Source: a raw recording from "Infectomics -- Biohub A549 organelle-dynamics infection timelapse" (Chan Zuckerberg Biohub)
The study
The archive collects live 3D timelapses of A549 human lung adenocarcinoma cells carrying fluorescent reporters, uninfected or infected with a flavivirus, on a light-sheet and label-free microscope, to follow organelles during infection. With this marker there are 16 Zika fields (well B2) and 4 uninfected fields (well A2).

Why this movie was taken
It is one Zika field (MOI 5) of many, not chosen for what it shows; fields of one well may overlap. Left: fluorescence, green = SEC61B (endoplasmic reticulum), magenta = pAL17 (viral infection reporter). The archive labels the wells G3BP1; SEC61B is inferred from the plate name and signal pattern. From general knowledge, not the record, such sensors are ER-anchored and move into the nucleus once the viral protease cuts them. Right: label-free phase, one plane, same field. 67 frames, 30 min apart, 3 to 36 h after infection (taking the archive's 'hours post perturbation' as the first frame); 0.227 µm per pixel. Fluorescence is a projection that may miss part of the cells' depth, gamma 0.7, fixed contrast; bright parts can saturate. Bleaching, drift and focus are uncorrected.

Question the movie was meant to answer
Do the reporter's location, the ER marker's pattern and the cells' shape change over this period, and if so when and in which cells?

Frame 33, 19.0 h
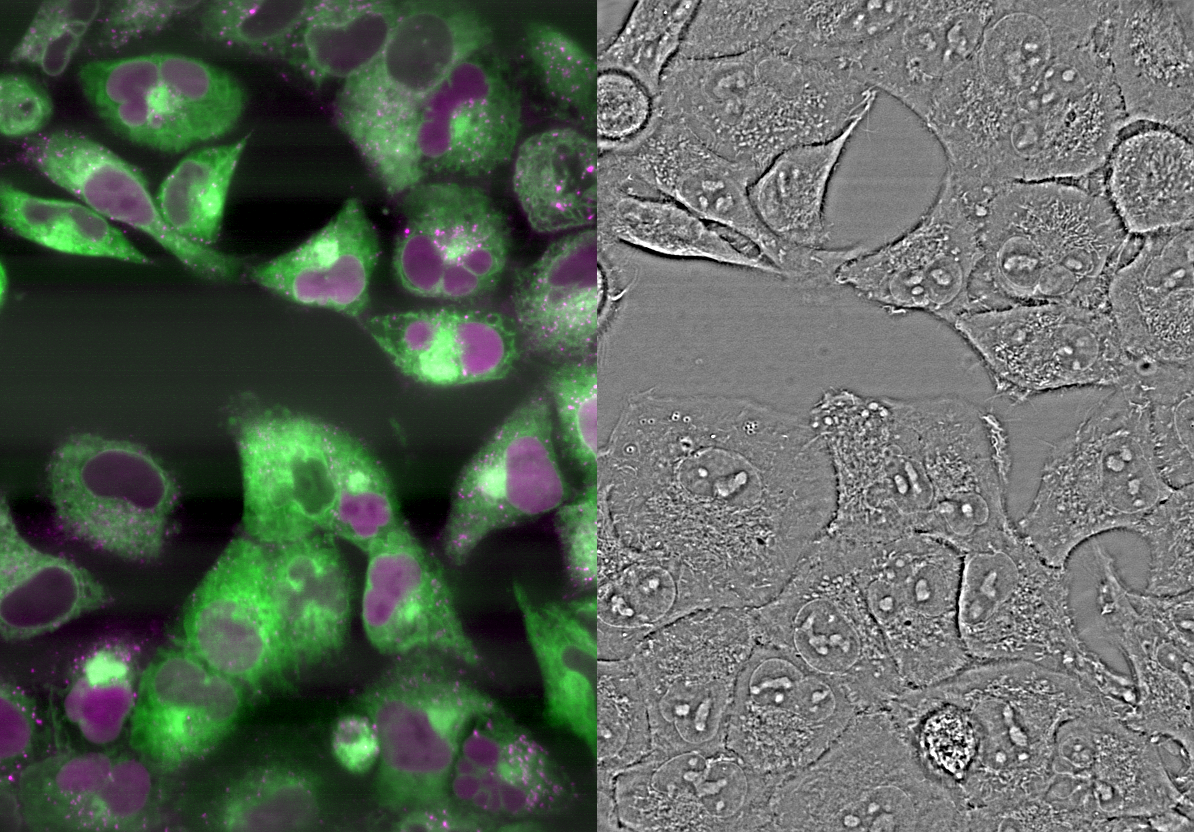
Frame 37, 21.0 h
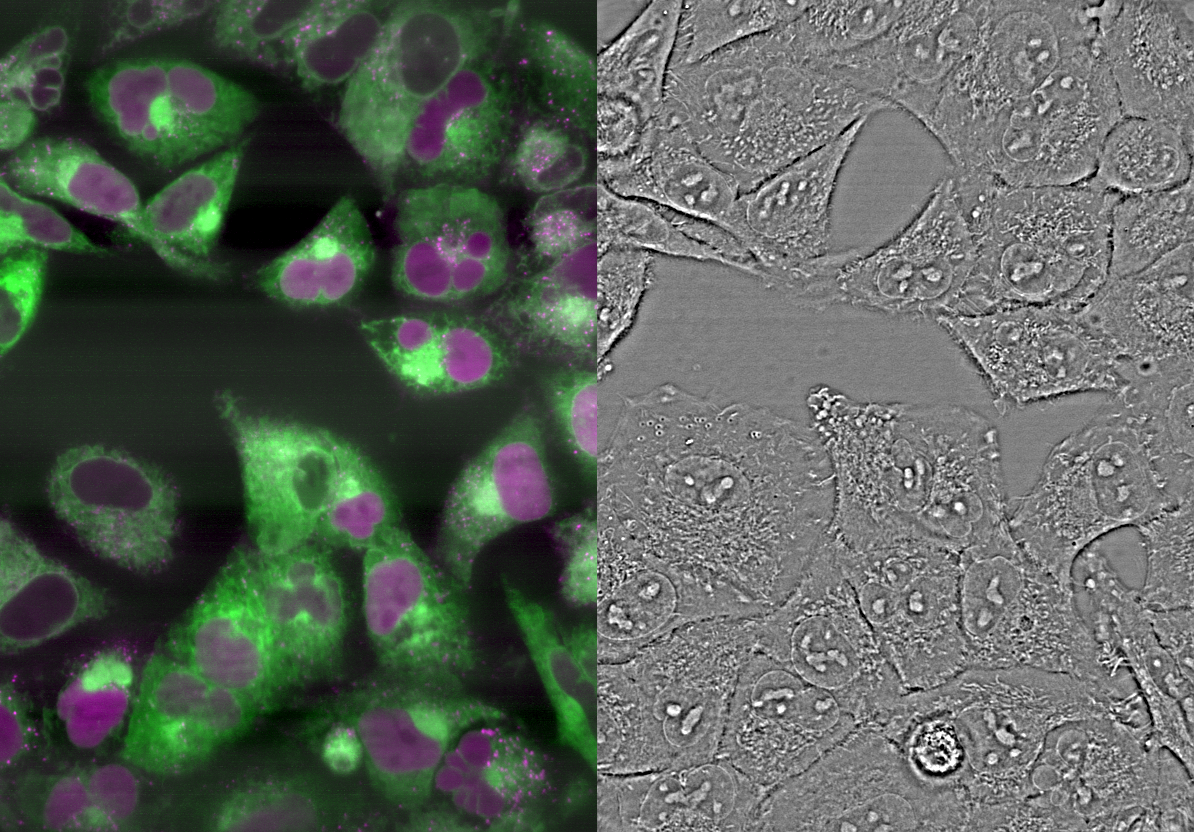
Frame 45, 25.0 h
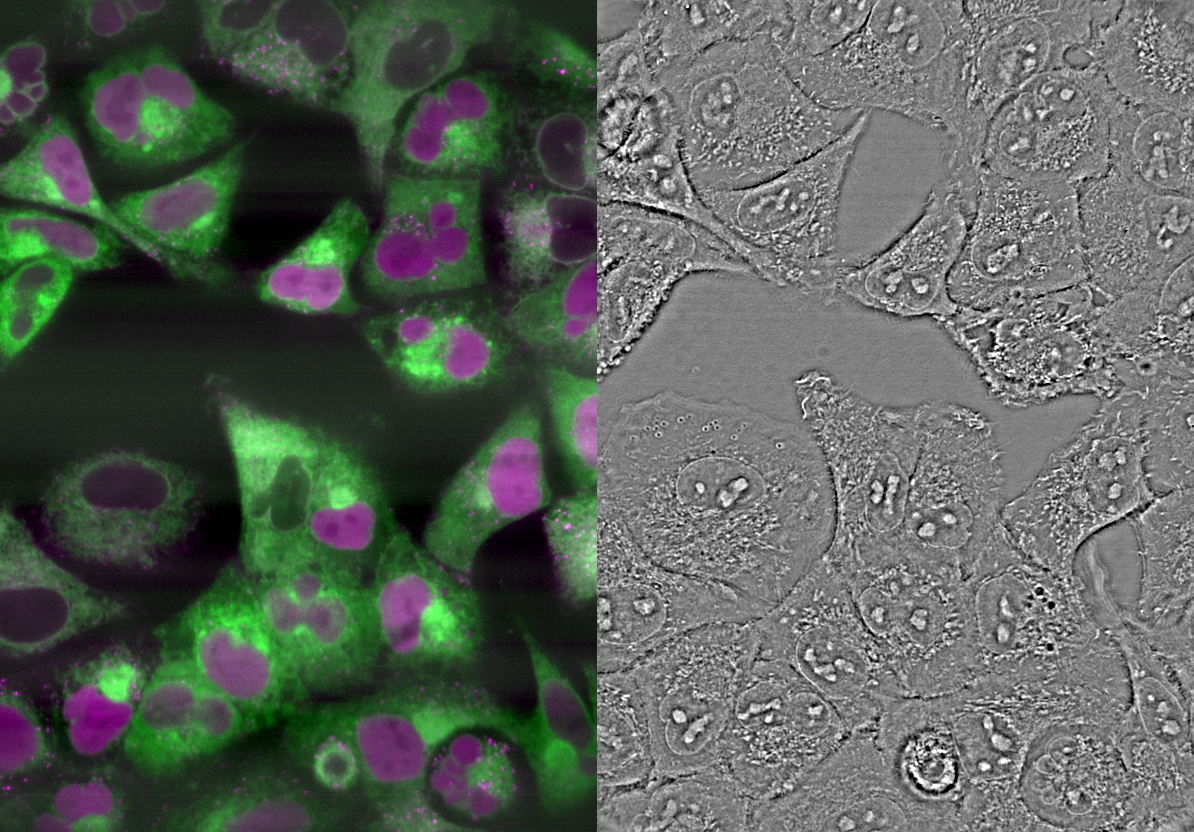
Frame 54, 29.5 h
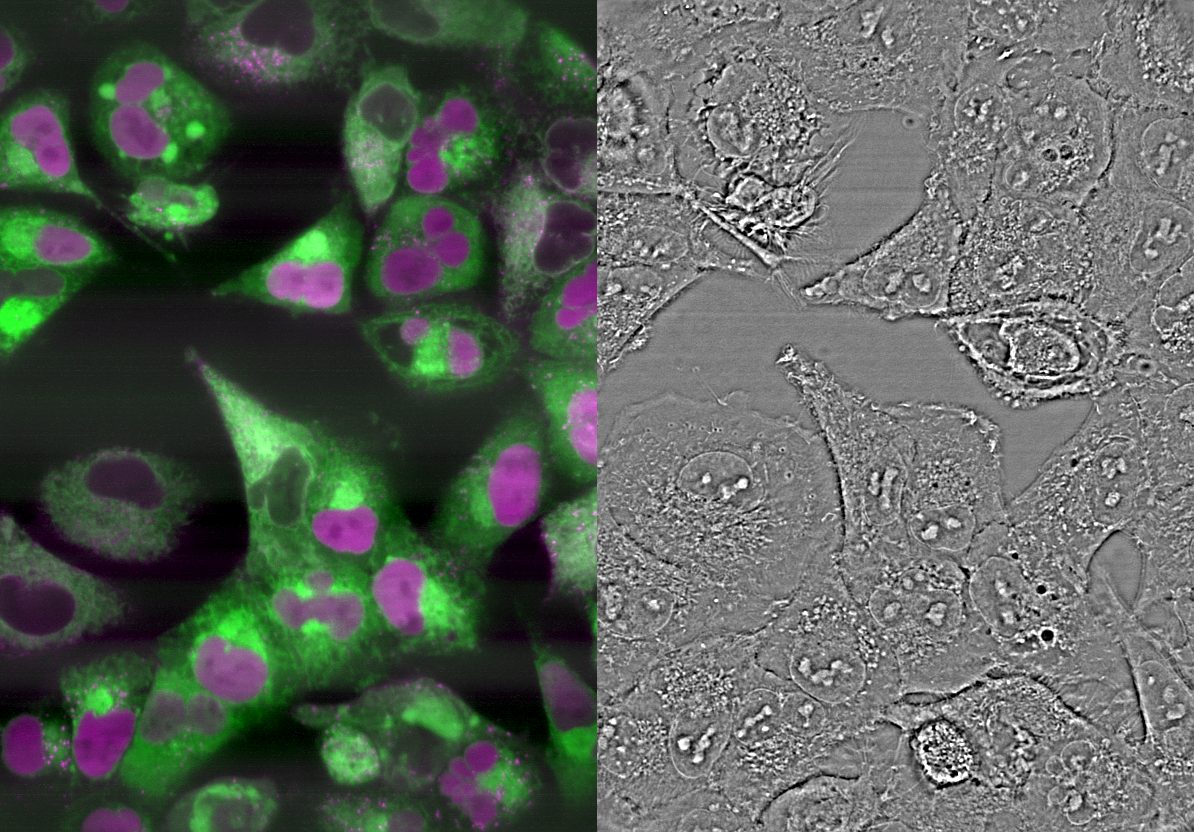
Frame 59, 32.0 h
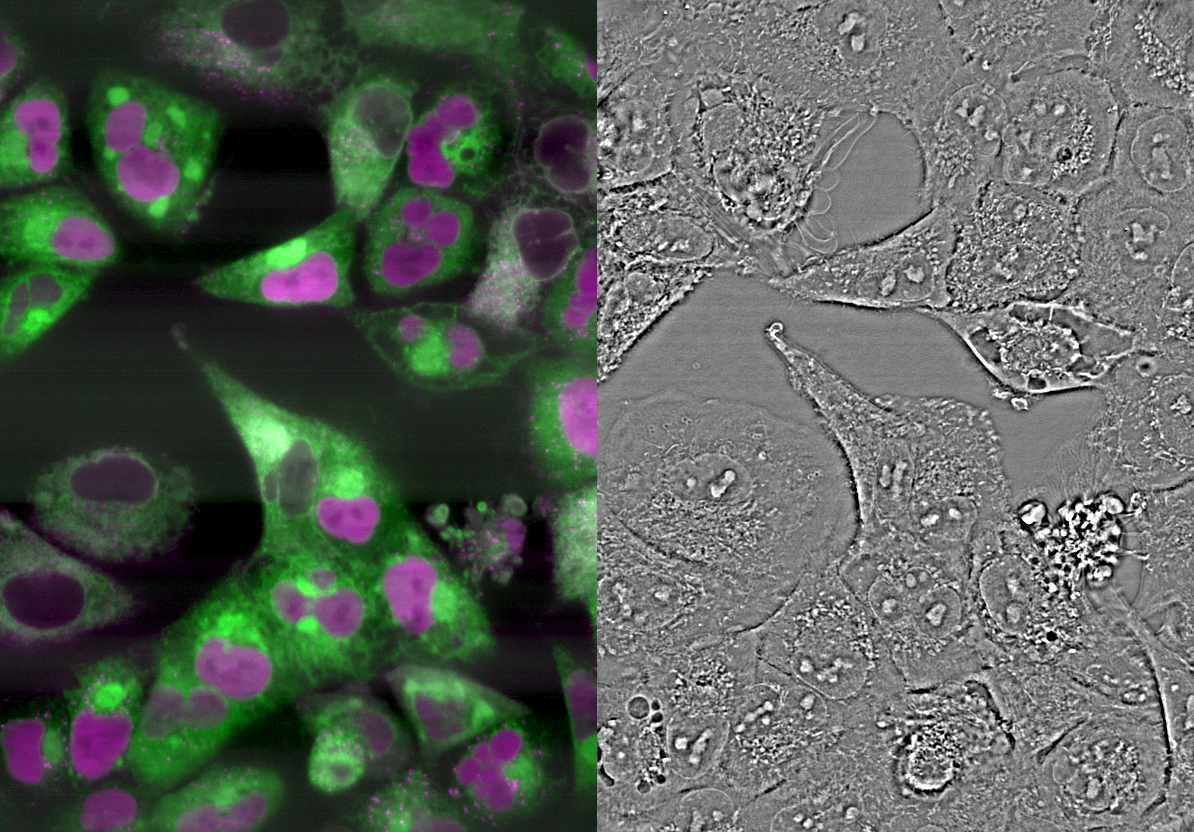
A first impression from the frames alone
Both reporter-positive cells that die first lose their compact ER patch hours earlier. The cell left of the small gap has a SEC61B patch at about 20-22 h that fades from 22.5 h; it is still spread at 28.5 h and collapsed at 29 h. The cell across the gap has a dense patch at about 16-22 h that weakens from about 23.5 h. By 27.5-31 h its SEC61B is mostly diffuse while nuclear pAL17 stays high, and it fragments by 31.5 h. The triangular and island-flank cells keep or re-form their patches and survive. In other work the perinuclear zone is a replication and aggresome-like structure, so its dispersal could mark ER stress passing into apoptosis, or lost protection. The notes treat patch fading and death separately. Only two deaths are seen, and the trinucleate-looking cell survives with no clear patch, so this is a hypothesis.

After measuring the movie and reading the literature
ER patches shrink hours before two deaths
In Zika-infected lung cells the bright ER clump shrank hours before death in three of three deaths that were followed, but it did not vanish, it re-formed in one of them, and a surviving cell lost its clump more completely, so a link to death is unproven.

The claim does not hold as stated: in 0 of 3 followed deaths had the ER patch gone before death. The test it needs, blind scoring of patches and outcomes in many cells, was not possible here, and my automated substitute failed inspection.

Zika-infected cells in this field gather SEC61B-labelled ER into a bright patch beside the nucleus while the reporter enters the nucleus. The first reader proposed that the two cells that die first lose this patch hours earlier, perhaps as ER stress passes into apoptosis.

The deaths are real: cell A collapses between 28.5 and 29 h, cell B fragments between 31 and 31.5 h. The patches do change. A's falls from saturation to 0.75 and its area from 25 to 9 um2 between 22.5 and 24.5 h, then recovers to 0.86-0.97. Its contrast reaches 6 just before collapse, partly because the surrounding cytoplasm dims. B's falls from 0.90 to 0.73 within an hour and on to 0.56, but stays bounded to the last live frame and the cytoplasm does not brighten. In a second field a third cell's patch shrinks from 50 to about 8 um2 but stays compact until the cell fragments at 33.5 h.

So what is seen is shrinkage about 5.5-9 h before death in 3 of 3 followed deaths. Against a specific link, the upper-left cell's patch shrinks at the same time as A's and B's, breaks into globules from 28 h, and the cell is alive at 36 h; the island-flank survivor's patch fades after 29 h. Survivors are followed only to 36 h.

Evidence the other way: an automated scan gave death flags in 3 of 36 shrinking patches against 2 of 111 others in five Zika fields (p 0.095), and 3 of 9 against 0 of 20 in an uninfected field (p 0.023). Of the seven main-field shrinkers, only three were genuine patches when viewed, and two of those three died. An association is therefore not excluded.

Projection could contribute: A spreads during the fall, depth may be missed, and saturation hides the onset. A field-wide step is unlikely.

Perinuclear ER convergence in Zika infection is known (PMC10754076). Later shrinkage and its timing before death were not found in the papers opened, nor in the record. Cause, mechanism and the patch's identity are untested. Best reading: remodelling that occurs in dying and surviving cells, with no demonstrated predictive value.

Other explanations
1. Abrupt patch shrinkage (not dispersal) goes with later death. For: 3 of 3 followed deaths; 2 of 3 verified shrinkers in the main field died. Against: too few, noticed after looking, one survivor. About 20%.
2. Flattening or a local z-shift, in a projection that may not span the cell's depth, lowers apparent patch size. For: A spreads over 19-24 h; A, B and the binucleate cell drop nearly together. Against: field mean and sharpness steady; flank patch brightens then. Could have produced part or all of it; about 15% as main cause.
3. First reader: dispersal marks ER stress passing into apoptosis, or lost protection. No stress, caspase or dsRNA readout; the patch is not dispersed before any of the 3 deaths. Under 5%.
4. Bleaching or display scaling. Saturation hides early changes and makes the start of the fall uncertain, but a step in some cells while the flank patch brightens is not bleaching. Under 3%.

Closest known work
Nearest: PMC10754076 (opened by keyword). Live SIM of Zika-infected cells: ER clusters grow, merge and converge into large perinuclear main replication compartments from about 16 to 28 hpi. Same: perinuclear ER concentration over the same hours. Differs: its text has no match for death, apopto-, dispers-, disassembl-, dissol- or collapse. Left as new: later shrinkage and re-forming of the patch, and its timing relative to death.
PMC9640912 (opened by keyword): cleavable nuclear reporter plus ER marker in dengue; nuclear reporter from about 8 hpi, perinuclear ER signal rises with it. Passages read report no patch shrinkage or death.
PMC8038490, PMC7838309 (openings only): Zika, ER stress, CHOP, apoptosis; no single-cell patch timing in what was shown.
PMC11915877 (opening only): JEV NS1 concentrates perinuclear ER.

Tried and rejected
- 'Patch lost before death': fails in A (re-forms), B (dim but bounded) and the third cell (compact).
- Field-wide focus or exposure step at 22.5-24 h: not found; local z changes untestable in a projection.
- Candidate death in field_B_2_002002 (left, frames 50-53): a mitosis; daughters again hold compact ER.
- Automated scan (Fisher tests). It recovers A, B and the third cell. Flagged deaths among shrinkers versus the rest: main 2 of 7 v 0 of 21 (p 0.056); five Zika fields 3 of 36 v 2 of 111 (p 0.095). Dimming by 20% or more: Zika 4 of 58 v 1 of 89 (p 0.079). Uninfected field: shrinkage 9 of 29 tracks with 3 of 9 v 0 of 20 flagged (p 0.023); dimming 3 of 13 v 0 of 16 (p 0.078). All lean against 'no relation'; the uninfected result suggests that any link is not infection-specific. But inspection of the 7 main-field shrinkers showed 4 false ones: two sites in reticular ER of what looks like one cell, one with no patch, one on a cell process. The scan therefore cannot give a survivor rate, and I do not use it as evidence either way. Tracks and death flags outside these and the third cell were not checked.

